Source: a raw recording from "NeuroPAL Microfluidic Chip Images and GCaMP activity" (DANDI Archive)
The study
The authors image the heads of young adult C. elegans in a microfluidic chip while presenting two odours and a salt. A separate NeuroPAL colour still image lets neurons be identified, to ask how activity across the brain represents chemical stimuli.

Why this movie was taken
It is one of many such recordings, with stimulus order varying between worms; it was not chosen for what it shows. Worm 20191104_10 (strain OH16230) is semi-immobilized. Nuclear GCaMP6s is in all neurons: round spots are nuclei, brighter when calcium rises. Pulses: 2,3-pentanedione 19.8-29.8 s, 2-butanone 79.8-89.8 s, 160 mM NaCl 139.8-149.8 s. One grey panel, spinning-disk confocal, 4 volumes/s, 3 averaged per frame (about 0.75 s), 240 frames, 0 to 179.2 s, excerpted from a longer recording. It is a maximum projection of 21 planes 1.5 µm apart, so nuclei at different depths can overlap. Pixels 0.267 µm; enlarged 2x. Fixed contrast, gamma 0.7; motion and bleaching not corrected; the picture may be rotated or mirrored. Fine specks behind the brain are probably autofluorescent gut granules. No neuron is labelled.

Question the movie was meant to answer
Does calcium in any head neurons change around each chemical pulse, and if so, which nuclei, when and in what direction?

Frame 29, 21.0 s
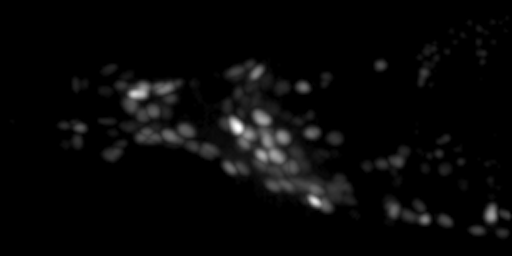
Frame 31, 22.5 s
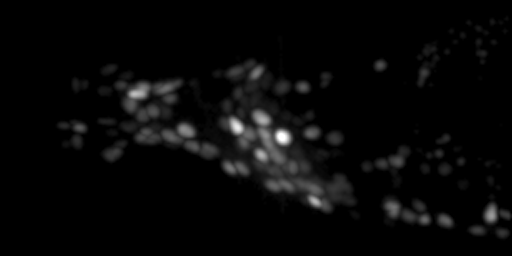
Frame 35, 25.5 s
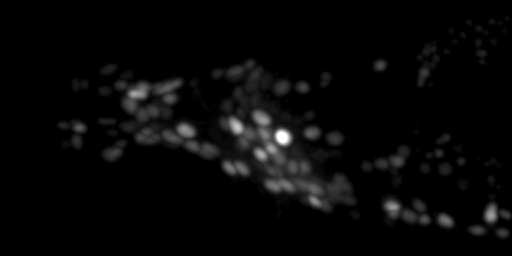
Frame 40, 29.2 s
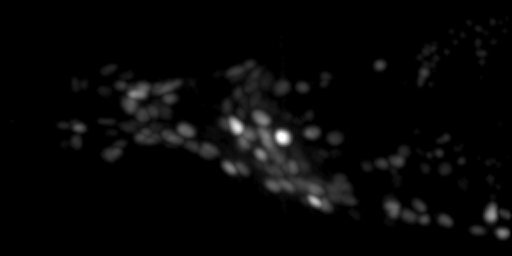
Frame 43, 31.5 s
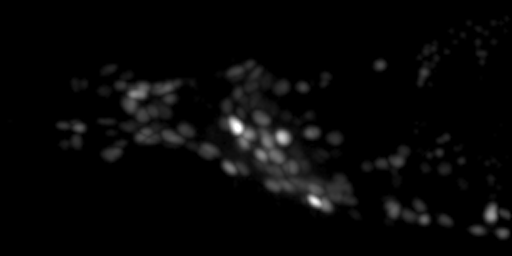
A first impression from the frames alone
Two neighbouring off-type neurons split by odour: one rebounds after 2,3-pentanedione, the other after butanone. Seen: the large nucleus rises again after 2,3-pentanedione (from 30.7 s, bright at 35-41 s) and after salt (about 151-154 s). After butanone it stays low from 91.5 to about 107 s. The fainter nucleus behind it does emerge after butanone (about 94.5-100 s), and rises only weakly and late after the other two pulses. Known: the two AWC cells are functionally asymmetric; AWC-ON is linked to butanone and AWC-OFF to 2,3-pentanedione, and AWC gains calcium on odour removal. Inference: the missing butanone rebound may be left-right sensory asymmetry rather than network gating, which the notes do not consider. Against it: the large cell also dims during butanone and stays dim for about 20 s afterwards, and the faint cell also rises after 2,3-pentanedione.

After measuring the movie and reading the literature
Two neighbouring worm neurons rebound after different smells
In one worm, tested once with each chemical, one head neuron rebounded strongly when 2,3-pentanedione and salt ended but not when butanone ended, while a fainter neighbour rebounded after all three and most after butanone; which neurons they are, and why, is untested.

The test that would decide this, naming the two nuclei with NeuroPAL, could not be run, and one other worm speaks against a general rule. What follows is one worm and one pulse per chemical.

The observation holds. The large nucleus rebounds after two of three pulses: 19 to 54 after 2,3-pentanedione and 16 to 54 after salt, but 22 to 18 after butanone. It then stays at 14-15 until about 105-108 s and climbs slowly. The faint nucleus behind it rebounds after all three, somewhat more after butanone, starting 2.5-3.5 s after each pulse. Its butanone rebound is its own, since its bright neighbour is then at its lowest; after the other pulses some stray light is possible. Both nuclei also blip at every pulse onset. Other nuclei blip weakly too, and a third nearby nucleus recovers after all three pulses, so a shared class is only suggested.

Two measurements weaken the sensory reading. Late in butanone the large nucleus is at its pre-pulse level (22.2 and 22.1), so it does not clearly show odour suppression; it sinks mainly after the odour ends. And although it starts climbing about ten seconds before a bright network cell flips, another network nucleus was already declining, and the large nucleus correlates 0.63 with the network outside pulses. Brain state is therefore a live rival, as is a salt-off neuron such as ASER.

AWC remains my leading guess at about 40%. Even then the reader's assignment is not secure. AWC-ON recovers slowly from high butanone and overshoots at low doses (PMC4935464), which might make the large nucleus AWC-ON, not AWC-OFF. Both AWC cells are already said to respond to both odours, citing this dataset's paper (PMC12324235).

The full split was clear in none of five other worms. In other6 one nucleus is the reverse of the large one, with no rebound after pentanedione and a strong one after butanone, but its partner is confounded by network activity and an overlapping butanone-ON cell. In other2 both candidates rebound after both odours. Three are uninformative, because the search used there also misses the faint nucleus in the main movie.

Maximum projection mixes depths, but unmixing keeps the difference, and 0.75-s averaging cannot create a 20-s one. The source paper was not open. What may be new is narrow: two neighbouring nuclei, recorded together, that differ after one butanone pulse. Labels, repeats and odour doses are needed.

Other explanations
(a) Network state suppressing LARGE's rebound (25%): LARGE is low through most of the opposite state (about 80-120 s), was already low before butanone, and correlates 0.63 with a network cell; against, its climb begins about 10 s before the flip, and it halves in salt while network cells decline only gradually (e.g. 94 to 78). (b) LARGE is a salt-off neuron such as ASER and FAINT another class (20%): strong salt-off response; ASE and AWC respond to removal of benzaldehyde (PMC4577979). Against: shared blip, which is weak evidence since other nuclei blip too. (c) Follower interneurons of sensory off cells (10%): FAINT's lag, and a third nucleus alike. (d) Artefact or other (5%): clipping and drift excluded; part of FAINT's rise after pentanedione and salt could be light from LARGE. (e) Stimulus order or adaptation could contribute to any of these: one order in this worm, although LARGE rebounds fully to the third pulse.

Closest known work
Nearest opened: PMC4935464 (passages): AWC-ON calcium falls in butanone, overshoots on removal at 11 nM-11 uM and recovers slowly above that. Same: off responses and slow recovery. Differs: identified single cell, dose series; suppression during odour, which LARGE lacks relative to its pre-pulse level. PMC12324235 (passages): ablating AWC-OFF or AWC-ON alone abolishes attraction to pentanedione or butanone respectively, though both cells respond to both. Same odours; the passages read show no paired off-traces. PMC4577979 (passages): both AWC and both ASE cells respond alike to benzaldehyde removal. PMC2213652 and PMC5142811: abstracts only, AWC asymmetry and asymmetric AWC dynamics in heat avoidance. Left as possibly new: only that two neighbouring nuclei recorded together in one worm differ in rebound after a single butanone pulse.

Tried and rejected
Bleed-through as source of FAINT's butanone rebound: rejected, since LARGE is at its minimum then and the far edge (303,153) rises 3.6 -> 11.2. Not fully rejected for pentanedione and salt, where LARGE is bright, although FAINT starts later and local NMF keeps the rises. Clipping and drift rejected.
Projection, averaging, excerpting: depth is lost, so nuclei overlap, which could mix LARGE with the neighbour at (275,149) that brightens in butanone; NMF unmixing leaves LARGE without a rebound (10 units). A missing rebound in a nucleus seen alone at other times is not easily made by a maximum projection. Averaging to 0.75 s limits latencies and smears the blip; it cannot make a 20-s difference. The excerpt keeps 720 of 962 raw frames and spans all three pulses.
Network state: tested, only partly excluded. Onset-blip search in other worms: isolated blips, none at all three pulses like LARGE. The first off-cell search was confounded by head motion in other2 and repeated after shift correction. It also gave a dim anterior nucleus (65,125) recovering after all three pulses, not pursued. Salt literature search gave no test of identity.

